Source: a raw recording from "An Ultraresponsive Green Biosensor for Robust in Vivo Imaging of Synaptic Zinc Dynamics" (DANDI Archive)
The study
Many cortical synapses release zinc with glutamate. The authors express hpGRISZ, a green sensor that brightens with extracellular (synaptic) zinc, by virus in neurons of mouse auditory cortex, and test whether it can report sound-evoked zinc in vivo, before and after infusing the zinc chelator ZX1 or ACSF.

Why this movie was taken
It is one of several mice, here an ACSF control (SY0604, C57BL/6J male, P46, right auditory cortex, wide-field, 470 nm excitation). Top row: before infusion; bottom: after, with trials starting 52 min after the top row's ended; 28 trials each. Left: fluorescence, with separate contrast per row. Right: dF/F against the 1 s before sound, shared scale, mid-grey no change, white +0.67%, black -0.67%. A 100 ms broadband sound (6-64 kHz, 60 or 70 dB pooled) starts at 1.5 s in both rows. Clip 0-8.4 s, 85 frames, about 0.1 s apart (two raw frames averaged). Change panels use the middle half of trials at each pixel, smoothed, with dim pixels damped; single trials cannot be seen. Bleaching, movement, stray light and blood flow are uncorrected. No scale bar; the view may be rotated or mirrored.

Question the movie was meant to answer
Does fluorescence change after the sound, when and where, and does this differ before and after ACSF infusion?

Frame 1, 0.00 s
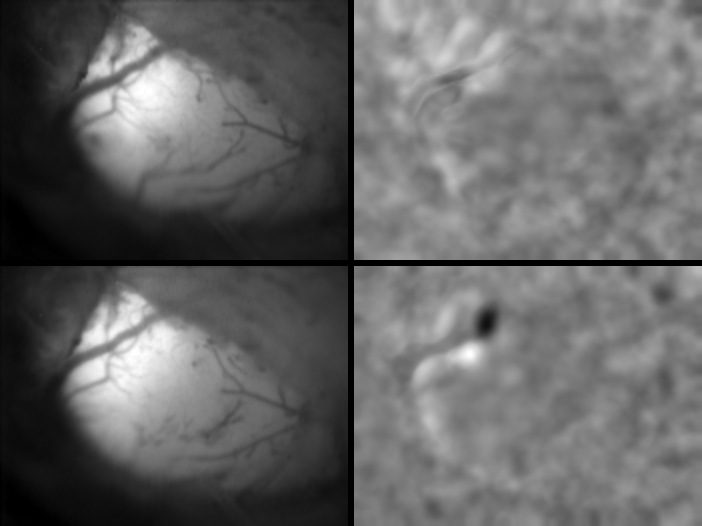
Neurons of the mouse auditory cortex carry hpGRISZ facing the extracellular space, where it brightens when zinc binds. In many cortical glutamatergic neurons, the transporter ZnT3 loads zinc into synaptic vesicles, so sound-driven firing can release zinc with glutamate; the zinc then modulates nearby receptors, notably NMDA receptors, before it is diluted and taken up. The sound will test whether that release is large and synchronous enough to register across the cortical surface. Because ACSF contains no chelator, this mouse shows how far infusion and elapsed time alone alter the response.

For now the cortex is awaiting the sound, 1.5 s away. The exposed tissue glows with sensor and background fluorescence, crossed by pial vessels that look dark because haemoglobin absorbs light. Its interior stays near mid-grey in both change maps, with no organised zinc-like signal. The strongest deviations follow the large vessel and the tissue margin, including paired bright and dark patches after infusion, so they probably reflect brain or vessel movement rather than zinc. After infusion, the lower surface vessels look fragmented, perhaps from altered focus, overlying fluid or perfusion, so the two rows may differ optically as well as physiologically.

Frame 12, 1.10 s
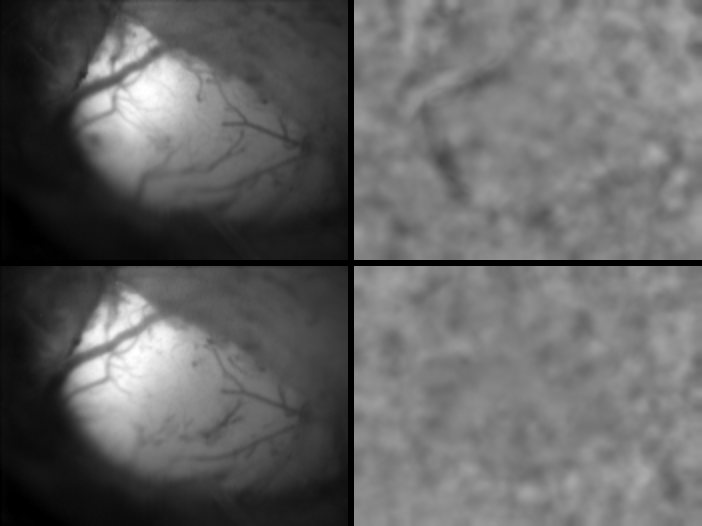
The auditory cortex is still in its pre-sound state, and no zinc-like signal emerges in either session. Across the tissue interior, hpGRISZ fluorescence stays near mid-grey with only fine flicker, so any ongoing synaptic zinc release shows no coordinated change across the cortex. Steady tonic zinc would be invisible here, because each pixel is compared with its own level in the second before the sound. From 0.5 s onward the frames belong to that reference, so their flatness is partly built in.

What does change is confined to edges. After infusion, the strong paired patches beside the large vessel fade by about 0.4 s, and thin outlines return briefly along the tissue margin before disappearing. Before infusion, a faint dark rim now follows the vessel and margin. These short-lived signals probably reflect small brain displacements, perhaps from breathing, pulse or body movement, that did not fully average out. A sound response would be more convincing inside the cortex, away from these borders.

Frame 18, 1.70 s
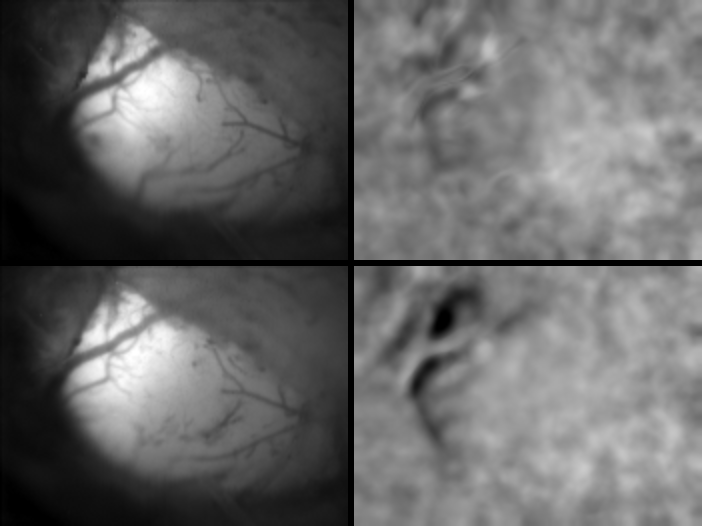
The auditory cortex now begins to respond to the sound. Before infusion, hpGRISZ fluorescence rises within about 0.1 s of onset and strengthens by 1.7 s, as a broad patch among the finer branching vessels, away from the large vessel; the tissue nearer that vessel stays close to baseline. This timing and interior position fit synchronous glutamatergic firing that releases vesicular zinc, though the rise is only a few tenths of a percent at most. Activity-linked flavoprotein autofluorescence could contribute, since it is also green under this excitation. A blood-volume increase would usually come later and darken the tissue.

After ACSF, the interior also brightens, but more diffusely and with less contrast, and the haze spills past the tissue margin, so the response is less certain there. The dark bands along the large vessel and margin appear by 1.4 s, before the sound, then deepen by 1.7 s. Displacement probably causes them, perhaps enlarged by a sound-triggered body movement.

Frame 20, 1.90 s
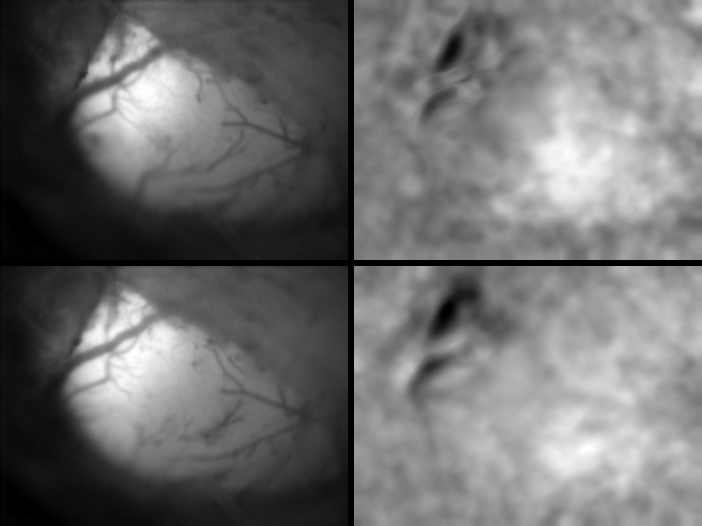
The auditory cortex gathers its response into a clear focus, still strengthening 0.3 s after the 100 ms sound ended. Before infusion, hpGRISZ fluorescence climbs at each step to about 0.5% above baseline and becomes near white among the finer vessel branches, while the brightest tissue near the large vessel barely changes. The response therefore does not simply follow baseline brightness; it probably marks where sound-driven input is strongest. Continued firing, zinc lingering outside the synapses and sensor kinetics could prolong the rise, but flavoprotein autofluorescence has a similar course in mouse auditory cortex, appearing at 0.2-0.3 s and peaking about 0.6 s after sound onset [PMC3714279].

After ACSF, a focus also emerges by 1.9 s, overlapping the lower part of the earlier one. It is almost as strong (about 0.45%), but haze that extends beyond the tissue lifts its surroundings too, so it stands out less. Its appearance makes a real cortical response more convincing than it was at 1.7 s.

Dark bands along the large vessel now deepen before infusion too, and persist after it, consistent with sound-triggered movement.

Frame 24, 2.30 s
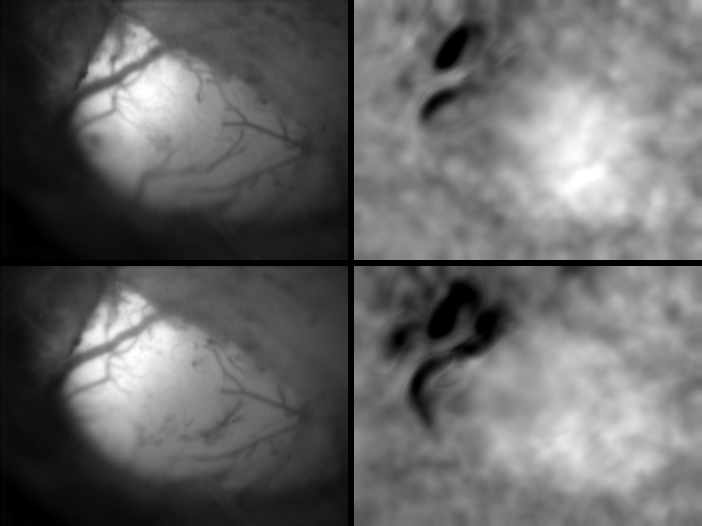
The auditory cortex reaches its maximum between 2.0 and 2.2 s, 0.5-0.7 s after sound onset, and is only just past it now. Before infusion, the focus averages about 0.55% above baseline, with small areas at the top of the display range, and the strong response spreads over neighbouring vessel branches; by 2.3 s it has slipped to about 0.5% and its widest extent is already shrinking. Tissue beside the large vessel still lags. Spreading cortical activity or lingering zinc could widen the signal, but a peak at this delay is also what flavoprotein autofluorescence shows in mouse auditory cortex [PMC3714279]. No interior darkening from increased blood volume is evident yet.

After ACSF, the cortex levels off near 0.4% from 1.9 to 2.2 s instead of climbing further, so the two sessions, almost equal at first, now differ by about a quarter. The compact focus of 1.9 s loosens into a broad, patchy rise.

The bands along the large vessel behave differently: after infusion they deepen at 2.0 s, fade, then return stronger at 2.3 s. Such rapid reversals fit displacement, perhaps body movement or breathing, better than zinc clearance. The steadier interior rise is therefore unlikely to be movement alone.

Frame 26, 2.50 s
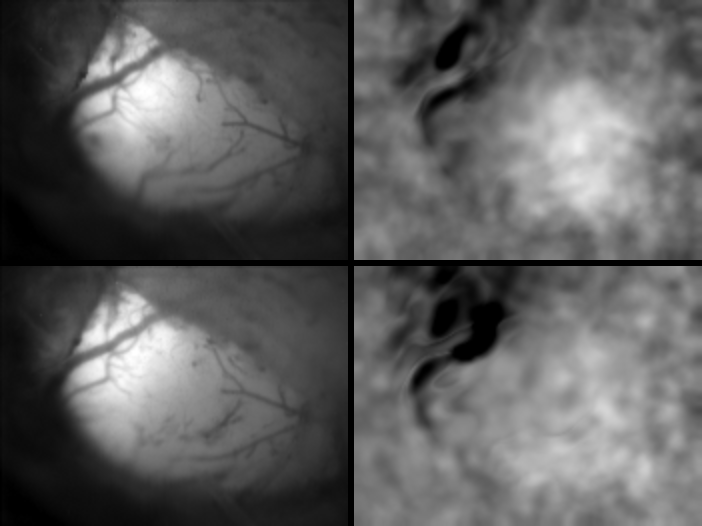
The auditory cortex is losing its response quickly, 1 s after sound onset. Before infusion, the hpGRISZ signal drops from about 0.5% to 0.36% in 0.2 s, its near-white core disappears and its broad surround retreats, but the same focus among the finer vessels remains clearly above baseline. After ACSF, the patchy rise falls in parallel, to about 0.26%.

Zinc leaving the sensor through dilution and uptake, as release wanes, could explain the decline. However, flavoprotein autofluorescence also wanes after an early peak, and growing blood volume absorbs light and cuts any green signal; in mouse auditory cortex blood-related signals follow at about 1.2 s after sound onset [PMC3714279]. Blood is probably already involved here: before infusion, tissue toward the large vessel and beyond the far side of the focus sinks below baseline, and a thin winding vessel beside the large one begins to darken in both sessions. The decay therefore cannot be read as zinc clearance alone.

After infusion, the dark bands along the large vessel itself shift rather than fading with the interior, further separating displacement from the cortical response.

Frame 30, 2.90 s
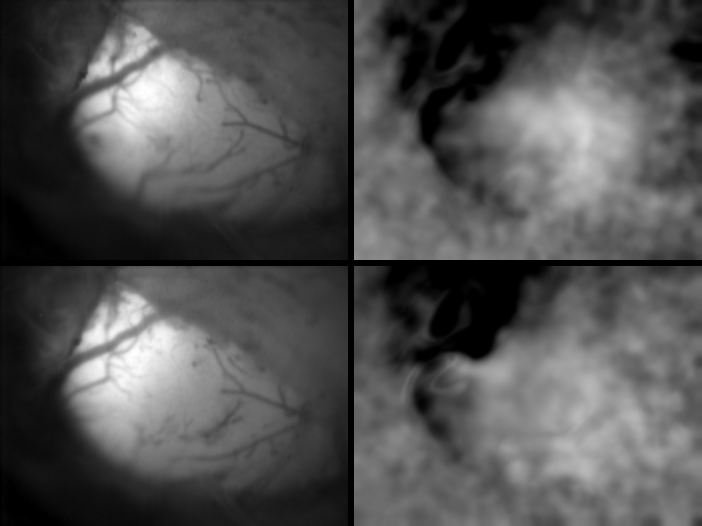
The auditory cortex keeps losing its response at 1.4 s after sound onset, while its blood supply probably takes over the green signal. Before infusion, the original focus falls at every step, from 0.32% at 2.6 s to 0.16% at 2.9 s; what is left lies more over neighbouring branches. After ACSF, the focus fades to the same level, about 0.17%, so the two sessions no longer differ much there. Waning release, waning flavoprotein autofluorescence and added blood could each contribute.

Darkening grows around the large vessel in both sessions, and before infusion it also runs along the adjoining tissue margin from 2.7 s and covers dim tissue well away from any sharp edge. Part of it follows a thin vessel that winds across and beside the large one, darkening along its length at the same place in both sessions. Dilation that brings in more absorbing blood is the likeliest cause, since displacement would brighten one flank while darkening the other. The straight rims of the large vessel and margin do still shift with movement. At 2.9 s, before infusion, the remaining rise reaches toward the large vessel; with darkness cutting into its other side, this is weak evidence for spreading zinc release.

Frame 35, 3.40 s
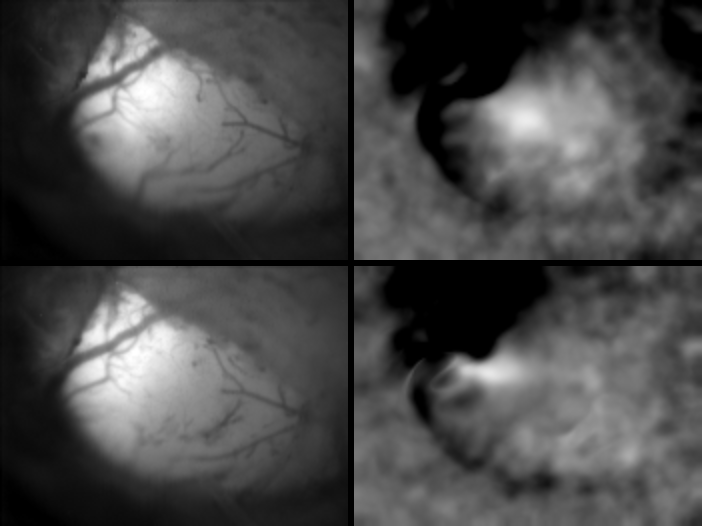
The auditory cortex has lost its original response by 1.9 s after sound onset, and vascular signals now dominate. Before infusion, the focus among the finer vessels, falling since about 2.3 s, reaches baseline at 3.3-3.4 s, while a compact bright spot of about 0.4% forms between it and the large vessel. After ACSF, the broad rise is gone by 3.3 s, as a patch at a different site, directly beside that vessel, brightens to near white.

The winding vessel that crosses the large one darkens steeply in both sessions, most strongly before infusion. Its vessel-shaped path and slow build-up fit a sound-evoked dilation that feeds blood to the active cortex, and dim tissue around the response darkens too, probably for the same reason. Falling zinc, waning flavoprotein autofluorescence and this blood absorption could all lower the original focus.

The new spots are poor candidates for spreading zinc release, because they arise late beside that darkness. After ACSF, the large vessel shows one dark and one bright rim and thin vessel outlines brighten, so local displacement probably makes that patch; the spot before infusion is less easily explained by a shift. A late average over the whole cortex would mix these signals with any remaining hpGRISZ response.

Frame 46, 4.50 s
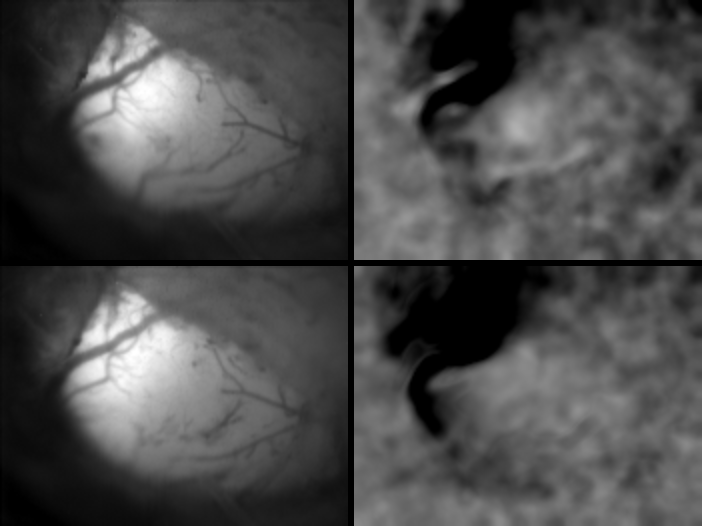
The auditory cortex sinks slightly below its pre-sound level by 3 s after sound onset, by about 0.1% across the interior in both sessions. Before infusion, the original focus has dissolved into flicker, and the later spot nearer the large vessel holds until about 3.6 s, then dims steadily to a faint trace. After ACSF, the patch beside that vessel fades as well and is gone by 4.5 s.

The winding vessel beside the large one reaches its darkest at about 4.0 s before infusion and 4.4 s after ACSF, 2.5-3 s after the sound, some 6% and 3% below baseline along its course. This late peak is typical of a dilation following neural activity, so added blood probably explains much of the dark core and some of the interior dip; bleaching or a slow metabolic undershoot could add to the latter. The broader darkness recedes in part before infusion but stays wide after ACSF while the patch there disappears, so patch and darkness are not a simple pair.

Before infusion, a thin bright streak comes and goes along a surface vessel near the opposite margin, clearest at 4.5 s. Slight vessel displacement is likely, though narrowing that uncovers fluorescent tissue would look similar. Loss of brightness thus does not show zinc clearance specifically.

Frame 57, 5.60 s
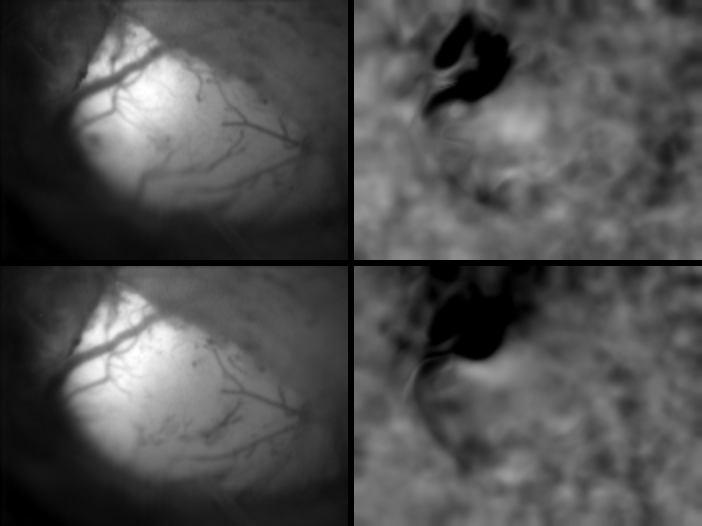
The auditory cortex stays about 0.1% below its pre-sound level 4 s after sound onset, and only a weak local signal stands above it. Before infusion, the spot between the old focus and the large vessel recovers modestly, from under 0.1% near 4.6 s to about 0.15% at 5.3 s, then weakens again. Its return while the neighbouring darkness shrinks argues against simple bright-dark pairing by displacement. A slow metabolic signal or locally reduced blood absorption is plausible; lingering zinc is possible but less likely, since the original focus faded long before.

The winding vessel remains dark in both sessions, still at well over half of its greatest darkening, as a slowly reversing dilation would. On top of this the tissue margin jumps from frame to frame: before infusion, its dark arm deepens at 4.7 s, clears at 5.2 s, returns at 5.3 s and weakens again. After ACSF, the darkness stays extensive until 5.2 s, then contracts as a small patch beside the large vessel returns to about baseline, brighter than its surroundings. Slow vascular recovery combined with small brain movements explains this better than renewed zinc release.

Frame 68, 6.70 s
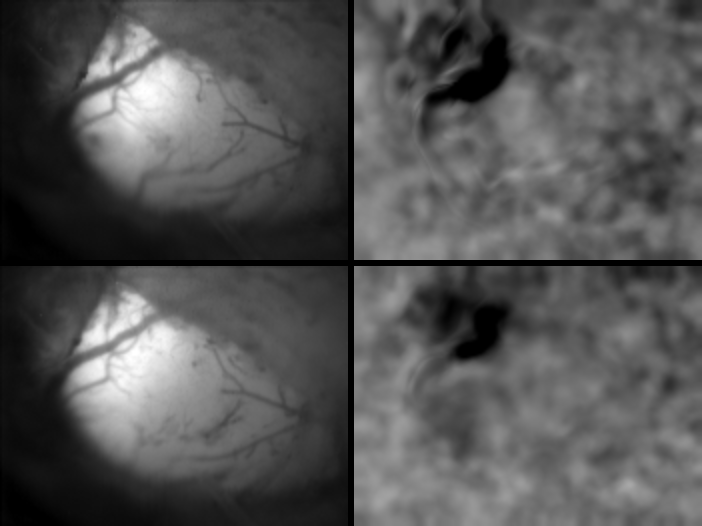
The auditory cortex remains slightly below its pre-sound level 5.2 s after sound onset, and its last local signals are fading. Before infusion, the spot between the old focus and the large vessel stays visible until about 5.8 s, then weakens until it is barely brighter than its surroundings by 6.7 s. So late and gradual a decline fits a slow metabolic or blood-related change better than lingering synaptic zinc. After ACSF, the patch beside the large vessel is gone by about 6.0 s.

The winding vessel brightens slowly back toward baseline in both sessions but is still clearly dark, and the darkness around it shrinks sharply after ACSF and more gradually before. A dilation reversing over several seconds accounts for this.

Before infusion, a dark arc along the tissue margin appears at 5.8 s, nearly clears by 6.1 s, returns at 6.3 s and is largely gone by 6.5 s. Reversals this fast point to continuing small brain movements, probably from breathing or the body, rather than renewed zinc release or vessel dilation.

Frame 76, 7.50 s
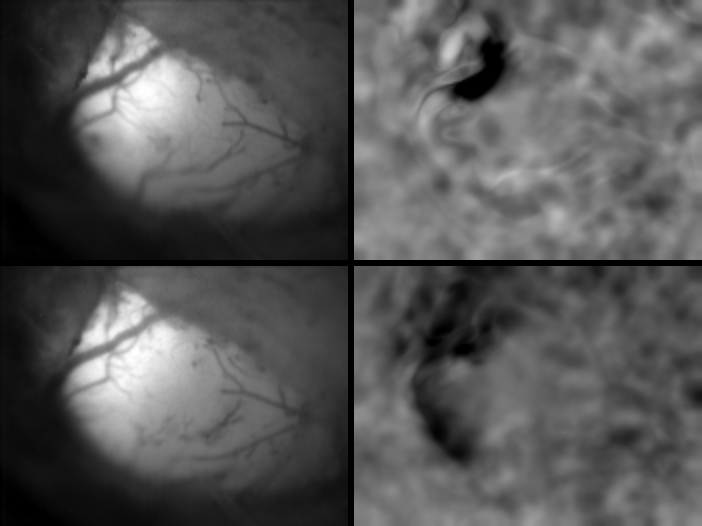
The auditory cortex shows no renewed zinc-like signal in either session 6 s after sound onset. Before infusion, the interior climbs from about 0.1% below its pre-sound level almost back to it; after ACSF, it stays lower, near -0.15%. A slowly falling blood volume would restore the signal in this way, while bleaching or lasting blood changes could hold it down after infusion. What remains active is probably the brain's mechanical and vascular state.

Before infusion, the tissue margin and the area across the large vessel turn bright by 7.4-7.5 s, and outlines of smaller vessels sharpen. After ACSF, a dark arc along the margin appears at 6.8 s, weakens, then deepens by 7.5 s. Opposite signs at the same border fit small shifts in different directions. The recurring streak on the vessel near the opposite margin now has a dark strip beside it, favouring displacement over the narrowing I considered at 4.5 s.

The dark core beside the large vessel persists before infusion despite these reversals; it still follows the winding vessel, so slowly receding blood volume is the likelier cause. After ACSF, where that vessel darkened less, the core breaks up by 7.4 s.

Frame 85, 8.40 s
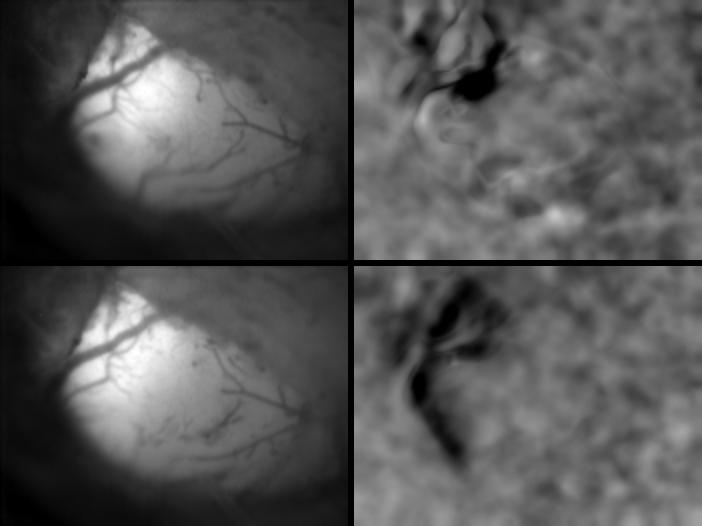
The auditory cortex ends the recording slightly below its pre-sound level, 6.9 s after sound onset, with no second zinc-like response in either session. The interior is about 0.1% down in both, which blood, bleaching or both could explain. A small bright spot flickers at the tissue edge before infusion, but it sits beside a dark patch and near the shifting vessel streak, so displacement or noise is likelier than release.

The brain has not fully settled mechanically. Before infusion, the margin brightens at 7.8 s, weakens by 8.0 s and partly returns; after ACSF, its dark arc deepens, weakens and peaks again at 8.2 s, when the large vessel also darkens briefly. The winding vessel beside it is still darker than before the sound in both sessions, more so before infusion, so its recovery outlasts the recording.

Overall, the sound evoked a prompt cortical rise that peaked 0.5-0.7 s after onset and was gone within about 2 s, with a peak about a quarter lower after ACSF, followed by a much longer vascular signal. Because no chelator was given, time, infusion or optics can reduce the response in this mouse; a ZX1 effect would have to exceed that loss to identify zinc.

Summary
Cortical neurons display hpGRISZ outside the cell, where it brightens if sound-driven firing releases vesicular zinc. From 0 to 1.5 s, the cortical interior stayed near baseline in both sessions. Within about 0.1-0.2 s of sound onset, fluorescence rose among the finer surface vessels. Before infusion, it formed a near-white focus by 1.9 s, peaked at about 0.55% between 2.0 and 2.2 s, then fell steadily to baseline by about 3.3 s. After ACSF, the rise began almost as strongly, levelled off near 0.4%, was patchier, and ended at the same time.

From about 2.3 s, a thin vessel winding across and beside the large one darkened along its length in both sessions. It was darkest at about 4.0 s before infusion and 4.4 s after, and had not fully recovered at 8.4 s, as expected for dilation after neural activity. Surrounding tissue darkened too. Late bright patches appeared nearer the large vessel at about 3 s, at a different site in each session, and waned by about 6 s. The large vessel's rims and the tissue margin repeatedly darkened or brightened, probably through small brain movements. The interior ended about 0.1% below baseline, with no second response.

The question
Partly answered. Fluorescence does change after the sound: the interior is flat at 1.1 s, brighter at 1.7 s, focused at 1.9 s, strongest at 2.0-2.2 s and much reduced at 2.9 s. It rises mainly among the finer vessels, away from the large vessel. After ACSF the peak is about a quarter lower and less focused (compare rows at 2.0-2.3 s; at 1.7 and 2.9 s they are nearly equal), so it was not fully stable without chelator. In the companion movies the peak also fell in two other ACSF mice, and in three ZX1 mice, so some loss needs no chelator. One mouse, trial averages and altered optics cannot show whether infusion, elapsed time or biology caused the loss here. Nor can the movie identify zinc: flavoprotein autofluorescence in mouse auditory cortex peaks about 0.6 s after sound onset, with blood signals following at 1.2 s [PMC3714279], close to the times seen here. Signals after about 2.5 s are increasingly vascular or mechanical.

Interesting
1. A winding vessel darkens after the sound in both sessions, by about 6% before infusion and 3% after, peaking 2.5-3 s after onset. A dilating artery is the likeliest cause, and its weaker response after ACSF parallels the weaker cortical rise. The vessel-shaped darkening is clear; its arterial identity is not tested. Measure vessel diameter with a plasma dye and record haemoglobin reflectance.

2. Before infusion, the brightest tissue moves from the original focus toward the large vessel between 2.9 and 3.3 s, and a spot remains there until about 6 s. Activity could spread between auditory fields, but darkening that erodes the first focus, slow metabolism or displacement could produce the same shift. Its presence is fairly clear, its cause uncertain. Map fields with tones, and compare a zinc-insensitive sensor, uninfected mice and ZnT3-knockout mice.

3. After infusion, lower surface vessels look fragmented while others remain sharp, even at 0 s. Local perfusion, overlying fluid or focus may have changed, which could affect the weaker response. The appearance is clear, its cause unknown. Image a fluorescent plasma dye or laser speckle flow at several focal depths before and after ACSF.

